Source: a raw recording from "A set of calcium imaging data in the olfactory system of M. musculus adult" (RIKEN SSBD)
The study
In vivo two-photon GCaMP imaging of the adult mouse olfactory system (sensory neuron cell bodies, their axon terminals in glomeruli, and mitral/tufted cells), comparing activity during nasal airflow and during odors at several dilutions.

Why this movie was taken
It is one trial of an odor and dilution series in the olfactory bulb of a living, tracheotomized mouse. GCaMP3 (brighter when calcium rises) is in mitral/tufted cells; that these are their dendrites in glomeruli is inferred. Odor: acetophenone 1:100 (inferred from the file label), for 12 s. Stimulus times are not recorded; onset at about 55 s, so an end near 67 s, is inferred from other trials. Artificial sniffing, about one cycle per 0.6 s (inferred). Both panels show the same 477 x 24 µm strip. Top: fluorescence, fixed contrast. Bottom: dF/F against the mean of 48-53 s, blurred by 4 µm: black no change, red +30%, yellow +80%, white +150% or more, blue -25%, cyan -50%. 268 frames, 0.104 s apart, each the mean of 3 scans, cover 48.0-75.8 s of an 81 s recording. No motion or bleaching correction, so drift can mimic dF/F changes.

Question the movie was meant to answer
Does fluorescence change around the odor period or with the sniff cycle, and if so where, when and in which direction?

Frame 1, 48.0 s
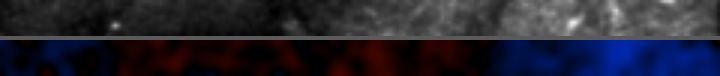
Mitral and tufted cells, the output neurons of the olfactory bulb, each send a primary dendrite into one glomerulus, where it branches into a tuft. There, axons of sensory neurons sharing one odorant receptor release glutamate onto the tufts, while periglomerular and short-axon cells provide inhibition. GCaMP3 in the mitral/tufted cells therefore reports calcium from this balance of excitation and inhibition, and odor can push it either way. Nasal airflow alone can also drive sensory neurons, partly through their mechanical sensitivity; in rodents, airflow without odor has driven the sensory axons of roughly half the glomeruli, to differing degrees (reviewed in PMC13116878). Acetophenone, due at about 55 s, will test whether these glomeruli respond above or below that airflow-driven activity.

The bulb is now in its pre-odor state. The brightest stretch, finely mottled with a few intense spots, is probably dendritic tuft neuropil of one or more glomeruli; the dim stretch holds less GCaMP3 or has lower resting calcium. The bright neuropil sits roughly 5-15% below its own baseline mean, least reduced beside the moderate neuropil, while the neighboring moderate and dim tissue is within a few percent of its mean. Resting calcium may thus be fluctuating differently between glomeruli, perhaps at a trough between sniff-driven rises, but one frame cannot establish a rhythm, and slight tissue movement could produce the same pattern.

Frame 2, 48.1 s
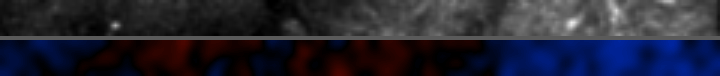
The mitral/tufted dendrites show no clear new activity over this tenth of a second. The bright neuropil is still below its baseline mean, and the reduction is now a little more even across it, including a part that was only weakly reduced before. The moderate and dim tissue stays slightly above or near its mean, with patches whose outlines shift from frame to frame as noise would make them.

Because the low state persists in a second frame and covers the whole bright region, single-frame noise is an unlikely cause. One possibility is that the tufts of that glomerulus, or group of glomeruli, share a calcium trough between sniff-driven inputs. The interval is only about a sixth of the inferred sniff cycle, and GCaMP3 typically takes hundreds of milliseconds to decay, so little change is expected even if calcium is cycling. A slight focus shift also remains possible; a rebound within the next few frames would favor a sniff-linked rhythm, though movement in time with the sniffs could imitate it.

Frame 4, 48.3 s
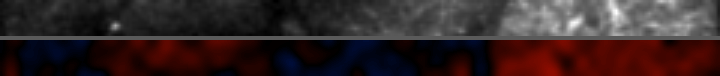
The mitral/tufted tufts in the bright neuropil have switched together from low to raised calcium, probably because sensory axons delivered a shared burst of glutamate. GCaMP3 there goes from roughly 10% below its baseline mean to slightly above it within one frame, then to about 10-12% above: a fast step followed by a smaller one. This is the rebound the previous note said would favor a sniff-linked rhythm. With odor not due for several seconds, airflow is the likeliest drive, although spontaneous network bursting could also synchronize the tufts.

The rise stops at the edge of the bright neuropil. The adjacent moderate neuropil slips from slightly above to slightly below its mean. The dim stretch beyond the small bright spot gains only about 4%, a frame before the bright tufts peak, and the far dim end hardly changes, so neighboring glomeruli seem to receive different input. The small dip next door is too close to noise to call lateral inhibition. The bright processes hold their places to within about 0.3 µm, so a uniform, sharply bounded rise fits calcium better than sideways movement; a focus change is not excluded. Only repeated cycles can establish rhythm.

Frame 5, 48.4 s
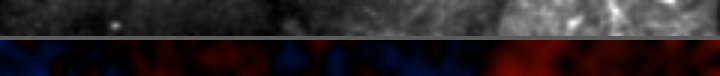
The mitral/tufted tufts are already coming down from their shared calcium rise, probably because the burst of glutamate has ended and calcium is being pumped out of the dendrites. In most of the bright neuropil, GCaMP3 falls from about 10-15% above its baseline mean to only a few percent above. That is roughly a third of the preceding trough-to-peak swing in a tenth of a second, quick but compatible with GCaMP3 decay. It fits a brief airflow-driven pulse better than a sustained step.

The decline is uneven: the tufts beside the moderate neuropil, across about 45 µm, stay near their peak. They may belong to a different glomerulus whose input lasts longer or arrives later, so the bright region may not be one unit as its uniform rise suggested. This zone is too wide to be explained by a small sideways shift of the border alone, though a focus change could still contribute. The moderate and dim tissue shows only weak, patchy changes close to noise.

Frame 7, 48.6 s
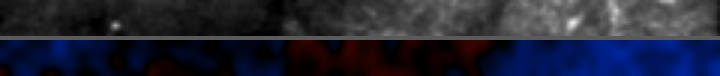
The mitral/tufted tufts have completed one calcium cycle, returning to about the low level where the movie began, probably because excitation stopped and calcium was cleared. Across the bright neuropil, GCaMP3 falls from a few percent above its baseline mean to roughly 10% below. The trough-to-trough time, about 0.5-0.6 s, matches the inferred sniff cycle, but this is only one cycle. Dipping below the mean need not signal inhibition, since that mean averages peaks and troughs.

The tufts beside the moderate neuropil fall last, staying at or just above their mean after the rest had dropped below and ending less reduced. This is compatible with later or longer input, but the difference is only a few percent in a single cycle.

The moderate neuropil now rises slightly above its mean, as it was during the first trough, so its weak opposite swing looks less like noise. It could reflect differently timed sniff input or lateral inhibition between glomeruli. Focus movement with each sniff could also produce it. The speed of the fall does not itself point to movement: the bright tufts take about 0.3 s from peak to trough, and GCaMP3 has decayed over about 0.2 s in beating heart cells (PMC4630588).

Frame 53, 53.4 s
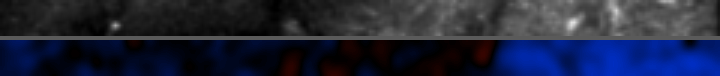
The mitral/tufted tufts are still cycling in calcium nearly five seconds later, before odor is due, and the rhythm has been steady: about 1.67 cycles per second, one per 0.60 s, which is the inferred sniff rate. Airflow repeatedly driving sensory axons is the likeliest cause. In the latest cycle, GCaMP3 across the bright neuropil rises from about 10% below its baseline mean to only 4-7% above, then falls to roughly 13-15% below. Successive peaks have sunk from about 10-13% to 5-7% and troughs have deepened slightly, so the whole rhythm is sliding down slowly, perhaps through bleaching, focus drift or waning drive.

The far dim end carries a faint version of the same rhythm, about 3% in amplitude and rising with the bright tufts, so airflow probably reaches it weakly too. The tufts beside the moderate neuropil keep time with the rest to within a small fraction of a frame on average, so the longer input inferred earlier is not a consistent feature.

The moderate neuropil swings the opposite way at the same rate, by only 1-2%. Repetition makes it real, not noise, but not necessarily neural: inhalation of clean air suppresses some mitral/tufted cells in other recordings (PMC6597857), while sniff-linked focus change could also do it. Sideways movement at the sniff rate is below about 0.1 µm in the bright neuropil, too little to explain its cycle.

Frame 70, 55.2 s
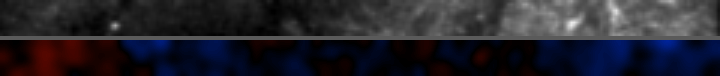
The mitral/tufted dendrites at the far dim end are probably beginning to respond to acetophenone. Within one frame, GCaMP3 there climbs from just below its baseline mean to about 6-8% above it, across some 80 µm ending near the small bright spot. That span fits a mouse glomerulus. The level itself is no higher than this end's small airflow-timed peaks before odor, which reached 6-7%. What sets it apart is the size of the step, about 9% in a tenth of a second and larger than any before, and its timing: the earlier ripple rose with the bright tufts, whereas this rise comes while they are low. Odor binding its sensory axons' receptor would release glutamate onto these tufts. The bright spot stays in place, arguing against sideways movement, but resting signal is low and onset is only inferred, so the rise must persist to count as an odor response.

The bright tufts meanwhile run another cycle, from about 13% below their mean to roughly 5% above, then fall again. Their decline is slower and shallower so far, perhaps from early odor input or ordinary cycle variation.

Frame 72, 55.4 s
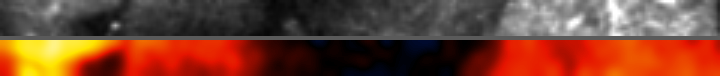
Acetophenone is now very probably driving at least three groups of mitral/tufted tufts. At the far dim end, the tentative rise persists and grows: GCaMP3 goes from less than 10% above its baseline mean to roughly 50-65%, then to 85-105%. The bright tufts join a frame later, moving from about 5% below their mean to 15-20% and then 30-40% above, well past their earlier airflow peaks. The dim stretch beyond the small bright spot, about 85 µm long, stays near baseline until the last frame, then jumps to about 30%. In three other trials of the same odor this dim stretch also turns on about a frame after the far end, so the order is not chance.

This staggered recruitment suggests glomeruli with different receptors. In other bulb recordings, more sensitive receptors are thought to fire earlier as odor builds up within a sniff (PMC12236928), although local inhibition could also delay the last group. The moderate neuropil stays near its mean, so its receptors probably bind this odor poorly, or inhibition cancels its excitation. Brightening stops at glomerulus-like borders and the bright processes hold their places, which argues against movement. Later sniffs will show whether the response lasts.

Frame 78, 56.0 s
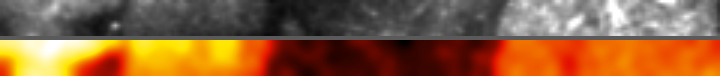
Acetophenone is now holding the mitral/tufted tufts in a raised-calcium state, with the sniff rhythm apparently riding on top in the bright neuropil. There GCaMP3 reaches about 50% above its baseline mean, sags to roughly 35%, then climbs again, its trough now far above the old airflow peaks. Each sniff probably renews glutamate release before calcium has cleared.

The other groups follow different courses. The far dim end plateaus, then climbs to nearly 150% at its core as the bright tufts rise again. The late-recruited stretch reaches about 80-90% and slips back slightly during that rise, consistent with later input in each sniff or with inhibition, though one cycle cannot decide. The dark wedge between these two stays much less active, probably a gap between glomeruli.

The moderate neuropil's silence, noted earlier, was only a delay: it rises to roughly 10-15%, with some fine processes becoming clearer. Weak, late excitation is possible, but a focus shift or light from active neighbors could contribute.

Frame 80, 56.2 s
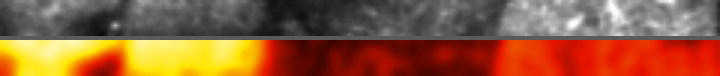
The mitral/tufted tufts of different glomeruli are now clearly cycling out of step under acetophenone. Over two frames GCaMP3 in the bright neuropil falls from about 50% above its baseline mean to roughly 35%, mostly in the second frame, and the far dim end's core slips from near 150% to about 120%. The late-recruited stretch instead climbs throughout, from about 70% to just over 90% on average and past 100% in its most active parts, its highest level so far.

This group was also recruited last and slipped back while the bright tufts rose, so a later phase within each sniff now looks likelier than chance variation. Its receptor may need more odor to fire its sensory axons, or early inhibition may hold its tufts back; the movie cannot separate these.

The tufts beside the moderate neuropil again fall least. The moderate neuropil flickers, then reaches about 15% in patches, perhaps sharing the late phase, but this is still close to noise.

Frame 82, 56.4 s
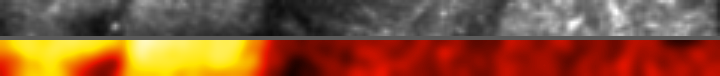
The mitral/tufted tufts in the bright neuropil are dropping into a deeper trough between sniffs, probably because glutamate release pauses and calcium is cleared. GCaMP3 there falls from about 35% above its baseline mean to roughly 20%, nearly all in one frame, then levels off. This trough is lower than the one before it and only modestly above the old airflow peaks of 5-13%, so the raised floor that odor gave these tufts is already sinking.

The far dim end also declines, to about 90-100% at its core. The late-recruited tufts stay high, averaging 90-100%: those near the small bright spot peak and ease back to just above where they started, while their opposite edge slips, which further supports their later phase.

The moderate neuropil rises as the bright tufts fall, from about 14% to 20%, and fine, probably dendritic, processes stand out. This repeats its pre-odor opposite swing, now more strongly, so late excitation or release from inhibition is plausible. Yet such an opposed change could also come from sniff-linked focus movement, even though the bright processes hold their places.

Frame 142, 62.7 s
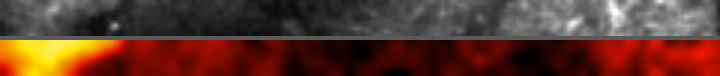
Acetophenone's response has become selective: the far dim end still cycles strongly, while the late-recruited tufts have nearly shut off. GCaMP3 at the core of the far end runs between about 50% and 100% above its baseline mean, whereas the late group has fallen from about 100% to roughly 12-26%, having lost half its signal by about 58 s. Odor is probably still present, so this group's sensory axons may have adapted, or periglomerular inhibition may have built up locally. Bleaching or loss of all odor would not spare its neighbor so well.

The bright tufts have now split. Those beside the moderate neuropil are back in their pre-odor range, dipping to about -12% and recovering to about 8%. The rest still run from about -4% to 26%, so they keep part of their odor-raised level and a wider swing than airflow gave them. This suggests separate glomeruli, one of which adapts or is inhibited more completely.

The late group and moderate neuropil both crest as the bright tufts trough, about half a sniff cycle out of step. The moderate neuropil did this weakly before odor, so sniff-linked focus movement stays plausible there. The late group showed no such crest before odor, which favors odor-dependent late input.

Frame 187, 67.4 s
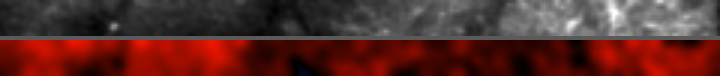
Acetophenone's drive is probably ending, because the far-end tufts, its strongest remaining responders, miss their usual rise. They were still reaching 70% above baseline on average, and over 80% at their core, at 66.8 s, little below the 62.7 s level, but GCaMP3 then falls in every frame to about 15-25% and keeps falling as the bright tufts rise again. With glutamate release from their sensory axons stopping, calcium is cleared, matching the inferred offset near 67 s. The same missed pulse follows odor onset by the same 12.5 s in three other trials, whose onsets differ by up to 0.7 s, so it is tied to the stimulus and not a chance lapse.

The bright tufts still cycle on schedule, from a trough of about -10% to -15% to a peak of about 7-18% above their mean, so their airflow-driven input continues and sniffing has not paused. That trough is no deeper than those before odor, so it gives no sign of extra inhibition here.

The late-recruited tufts instead rise from about 9% to just over 20%. That is no higher than their other recent crests, but they now hold it as the moderate neuropil fades, making shared focus movement a weaker explanation. Release from inhibition as the far end quiets, or a small off-response, is possible.

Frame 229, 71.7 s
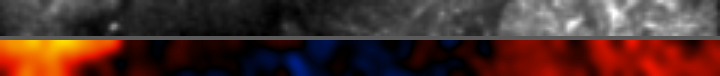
The far-end mitral/tufted tufts are strongly active again, so the 67.4 s fall was a temporary drop and not the end of their response. GCaMP3 there now cycles between about 25% and 55-65% above its baseline mean. Before odor this stretch pulsed by only about 3% with each sniff, so airflow at its former strength is an unlikely cause. Acetophenone lingering in the mucus or airway could be refreshed by each sniff, while the brief gap may be the moment the odor line switched. The gap and recovery repeat in three other trials. Brief inhibition around offset followed by rebound could also explain the missed rise, but the sniff-timed swings point to continuing sensory input.

The late-recruited tufts have returned close to baseline, so their rise at 67.4 s was also short-lived. The bright tufts swing from about -5 to -8% up to 20% beside the moderate neuropil and nearly 30% elsewhere, clearly above their pre-odor peaks. The recovery is strongest beside the moderate neuropil, where peaks had sunk to about 5% before the gap; this argues against bleaching as the cause of that sag and suggests residual odor drive or fading inhibition. The far end still climbs slightly as they start to fall, about one frame later.

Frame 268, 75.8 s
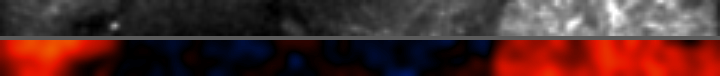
The far-end mitral/tufted tufts are slowly losing their acetophenone drive, but each sniff still excites them. GCaMP3 there now cycles between about 16% and 45% above its baseline mean, down from about 25-60%, which fits odor gradually clearing from the mucus or airway. The rise again starts about a frame after that of the bright tufts.

The bright tufts, including those beside the moderate neuropil, do not share this decline. They swing from about -5% to 22-28%, climbing in two frames and falling over three, a cycle roughly 1.5 times as wide as before odor. The same widening appears after odor in three other trials, which makes slow focus drift an unlikely cause; residual odor, stronger airflow drive or reduced inhibition remain possible.

The late-recruited tufts stay near or slightly below baseline and no longer crest at the bright tufts' trough, whereas the moderate neuropil still rises weakly then. The late group's earlier late-phase crest therefore probably depended on odor, since it was also absent before odor, although the moderate neuropil's small opposite swing could still reflect focus movement.

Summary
Each mitral/tufted cell sends its primary dendrite into one glomerulus, where it receives sensory-axon glutamate and local inhibition, so neighboring groups can respond differently. Before odor (48-55 s), the bright tufts cycled every 0.6 s, from about -10 to -15% up to +5 to +13%, probably driven by airflow. The far dim end carried a faint ripple of about 3% at the same rate.

At about 55.2-55.4 s, acetophenone probably recruited the far end, then the bright tufts, then the late group beside the far end. By 56.0-56.3 s, these groups reached nearly 150% (at its core), 50% and 100% respectively, cycling out of step. By 62.7 s the late group had nearly shut off. The bright tufts beside the moderate neuropil were back in their pre-odor range and the other bright tufts were still partly raised, while the far end pulsed strongly.

Around 67.4-67.9 s the far end fell to about 5% above baseline, then abruptly resumed pulsing at about 68 s. Its pulses weakened to about 16-45% by 75.8 s, while the bright tufts cycled more widely than before odor.

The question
The movie largely answers this. Fluorescence clearly rises around the inferred odor onset, at different times and for different durations: 55.2-56.2 s shows recruitment, and 62.7 s shows selective persistence. No strong odor-onset decrease appears. Fluorescence also cycles at 1.67 per second, the inferred sniff rate: strongly in the bright tufts throughout, weakly in the far end before odor and strongly there from odor onset. During odor the late group and moderate neuropil crest about half a cycle from the bright tufts. Three other trials of the same odor repeat the recruitment order, the late group's fade and the gap. The borders and stable processes (sniff-timed shifts of roughly 0.1 µm) favor calcium over sideways movement.

Three things stay open: stimulus and sniff times were not recorded, no air-only or blank trial was compared, so acetophenone is not proven as the cause, and focus movement could explain the moderate neuropil's small opposite swings.

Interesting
1. The far end loses about one pulse near the inferred offset, then resumes for at least 8 s, while the bright tufts keep cycling. In all four trials the gap bottoms 12.5 s after odor onset, so it is tied to the stimulus. Valve switching may briefly interrupt residual odor, or inhibition may silence these tufts. The gap is clear; its cause is not. Record odor concentration and airflow, and repeat with blank switching and GABA blockers.

2. The late group starts last, peaks as the bright tufts fall, halves by about 58 s and is nearly gone by 62 s. Less sensitive, adapting receptors or local inhibition could do this. I am confident of the time course and of the half-cycle phase, which recur in the other trials, but not of the cause. Image sensory terminals across dilutions, with and without GABA blockers.

3. The bright tufts' cycle is about 1.5 times as wide at 71.7-75.8 s as before odor, while far-end pulses shrink. Residual odor may enhance airflow drive, or inhibition may have weakened. The same widening in three other trials makes focus drift unlikely; confidence in the effect is good, in the mechanism low. Test with longer recordings, air-only trials and a calcium-insensitive reference fluorophore.

